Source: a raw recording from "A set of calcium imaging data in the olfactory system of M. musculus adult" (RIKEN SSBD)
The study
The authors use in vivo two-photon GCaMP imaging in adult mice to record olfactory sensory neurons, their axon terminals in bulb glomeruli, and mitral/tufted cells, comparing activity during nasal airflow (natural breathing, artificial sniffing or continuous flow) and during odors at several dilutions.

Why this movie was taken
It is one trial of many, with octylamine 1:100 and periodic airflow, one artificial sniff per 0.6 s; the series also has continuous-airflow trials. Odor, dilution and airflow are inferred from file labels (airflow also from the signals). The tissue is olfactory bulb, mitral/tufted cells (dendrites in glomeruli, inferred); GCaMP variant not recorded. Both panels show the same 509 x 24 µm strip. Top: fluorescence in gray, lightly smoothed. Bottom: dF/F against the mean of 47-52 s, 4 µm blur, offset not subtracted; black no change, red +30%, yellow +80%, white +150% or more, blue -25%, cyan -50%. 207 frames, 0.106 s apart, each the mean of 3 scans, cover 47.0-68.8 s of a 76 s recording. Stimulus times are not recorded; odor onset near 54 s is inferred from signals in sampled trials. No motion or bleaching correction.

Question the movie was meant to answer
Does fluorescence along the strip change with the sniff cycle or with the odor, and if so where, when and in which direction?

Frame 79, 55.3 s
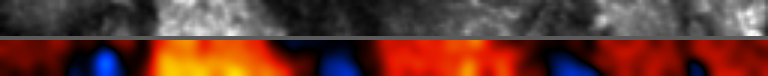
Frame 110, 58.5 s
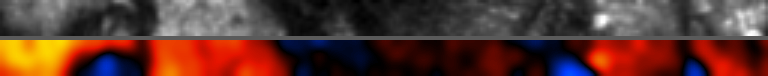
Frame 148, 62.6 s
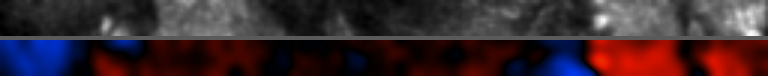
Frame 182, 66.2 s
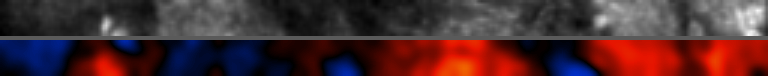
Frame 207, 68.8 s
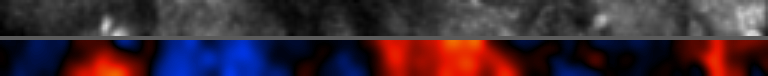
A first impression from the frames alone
The strongest odor responder answers one sniff, drops out by the next, then abruptly regains a stronger sniff response about 5.6 s after odor drive ends. The stretch is the brightest responder at 55.0 s, is decaying at 55.3 s and stays near baseline from 55.7 s although its neighbours respond to every odor sniff. At 65.6 s it is still near baseline, but at 66.2 s it is clearly raised and it stays active in the later frames. Per the notes, the return was rhythmic and larger than before odor. Silencing within 0.6 s and step-like return seconds later suggest a threshold or two-state process rather than only smooth decay of adaptation. Inference: depolarization block or desensitized input, fast presynaptic inhibition, or a self-sustaining inhibitory state that ends suddenly. The notes report irregular bursts in continuous airflow during and after odor, so raised intrinsic excitability of external tufted or mitral cells is also possible. By the last frames the opposite end's suppression is also lifting, so a wider state change cannot be excluded.

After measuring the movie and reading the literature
Glomerulus answers odor once, then bursts irregularly
In four of four recordings of one spot in a mouse's smell-processing tissue, the first whiff of an odor gave a very large response and the second gave no new rise (three recordings) or a small one (one), and activity came back later in irregular bursts rather than switching on again at a fixed delay.

What cannot be tested comes first: no axon, glutamate or spike signal, other dilution or other animal is available, so the cause is open. Everything below is one field in four trials.

The middle stretch behaves like a glomerulus of mitral/tufted dendrites with one very strong odor response. On the first odor cycle it rises two- to threefold above baseline in 4/4 trials. In the second cycle there is no new rise in 3/4 and a small one in the fourth, while the first bright territory rises strongly in the second cycle in 4/4 by the same measure. The second-sniff drive is small for any reasonable decay constant, but exactly zero only for some. Clipping affects 1-2% of pixels at the peak and lowers it slightly; averaging three scans could not hide a second response visible in neighbours; motion is at most 0.3 raw pixel. This half of the observation is real.

The other half, an abrupt return 5.6 s after odor, does not hold as described. The main trial has an event at 60.2 s as large as that at 66.2 s, and smaller ones at 62.1, 63.9 and 64.6 s; troughs fall nearly to baseline. The mean does rise from 0.07 to 0.35 around 66 s, which favours the reader. In the three sister trials, however, the same level is first passed at 67.6, 64.3 and 60.8 s, and all three also return to about 1.0 during odor. The reader's own refutation condition is met in 0/3 recurrences.

What repeats is raised, irregular activity after odor: 37-81% of frames above 0.2 after 62.3 s, against 0-7% before odor (4/4). It keeps a consistent phase with airflow in 2/2 periodic trials and not in 2/2 continuous ones. A rise in sniff amplitude is seen in 2/2 periodic trials but is significant in only one, and continuous trials show a similar rise, so increased airflow gain is not established. Clear bursts before odor occur in only 2/4. The quiet gap just after odor is clean in 2/4. A negative correlation with the first territory disappeared on detrending, so release from its inhibition lost its support.

The nearest paper opened shows transient or strongly adapting glutamate drive to the same dendrites; output adaptation with stable input, peripheral adaptation, long post-odor activity and breathing-entrained bursts are also in print. What is left is the combination in one glomerulus: collapse within one sniff, then irregular bursts. The source paper could not be opened and may plot these traces.

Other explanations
1. Two-state process with an abrupt exit (first reader): about 8%. Against: graded events from 60.2 s; return times 60.8-67.6 s in four trials; recurrence at a similar time 0/3. For: main-trial mean step at 66 s. A variable-latency switch is not excluded.
2. Peripheral adaptation of sensory neurons: about 40% as cause of the dropout. For: strongest responder; fast peripheral adaptation in print (citing Lecoq 2009). Against: bursts return during odor. Needs axon imaging; not run.
3. Intraglomerular or lateral inhibition: about 40%. For: bulb output can adapt while input is stable. Against: glutamate drive itself can adapt. Not run.
4. Depolarization block: about 10%. Calcium falls at tau about 0.25 s; block would often keep it raised (inference). Needs spikes.
5. Release from lateral inhibition causing the late rise: about 15%. The raw negative correlation with the first territory (r -0.41, -0.30, -0.66, -0.60) did not survive linear detrending (+0.38, +0.29, -0.13, -0.05), so it is only opposed slow trends.
6. Different dendrites for onset and late bursts: about 25% in part. Flank at x 496-512 and x 520-560 are relatively weaker late; core-edge r 0.90-0.94.
7. Drift, focus, bleaching, averaging, display: under 3% for the fast events; slow changes near x 570 and 715 may be drift or focus.
8. Changed sniffing or brain state: about 10%; right-territory sniff amplitude is stable in the periodic trials (0.29 to 0.28; 0.26 to 0.26), but state was not recorded.

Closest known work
Nearest: PMC8059884 (opened, passages): glutamate drive onto mitral/tufted dendrites can be transient after onset only, and becomes highly adapting over inhalations at higher concentration. Same: collapse after onset in one glomerulus. Differs: transmitter signal; no irregular post-odor bursts in the passages read. Left as new: collapse within one sniff followed by irregular bursts in the same glomerulus, seen in 4/4 trials of one field.
PMC8474650 (opened, passages): output adapts while input is stable; pulses 6 s apart.
PMC4585128 (opened, passages): habituation after 30 s odor is peripheral; minutes.
PMC13066794 (opened, passages): post-odor glomerular activity lasting seconds or longer, anticorrelated with odor response. Differs: here the strongest onset responder is raised later.
PMC4254087 (opened, passages): spontaneous mitral bursts with respiratory entrainment; over 100 s, rat single cells.
PMC5890244 (opened, passages): strongest ligand gives an early transient; first sniff only.
PMC3578271 (opened, passages): offset responses in juxtaglomerular cells.
PMC3610170 (opened, passages): per-sniff amplitude habituates in awake and anesthetized mice. PMC11908152 (opened, passages): no matching result.

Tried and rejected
Step-like return at a fixed delay: rejected, 0/3 sister trials. Late rise as release from the first territory's inhibition: its supporting correlation vanished on detrending. 'Doubled sniff gain': weakened, significant in 1/2, with a similar amplitude rise in continuous trials; AR(2) late-window p was 0.067 and 0.019. Motion: at most 0.3 raw pixel. Clean two-compartment account: core-edge r 0.90-0.94. First deconvolution used a tau fitted to the tested decay; repeated with fixed tau and neighbour controls. Whole-window onset timing was wrong and was redone on the first sniff: the middle lags the first territory by 0.05-0.10 s in 4/4, so it is not the earliest responder. Averaging three scans (0.106 s) leaves 5-6 frames per sniff and cannot remove a second response that the same frames show in neighbours; the movie stops at 68.8 s of 76 s, so later activity is unknown.

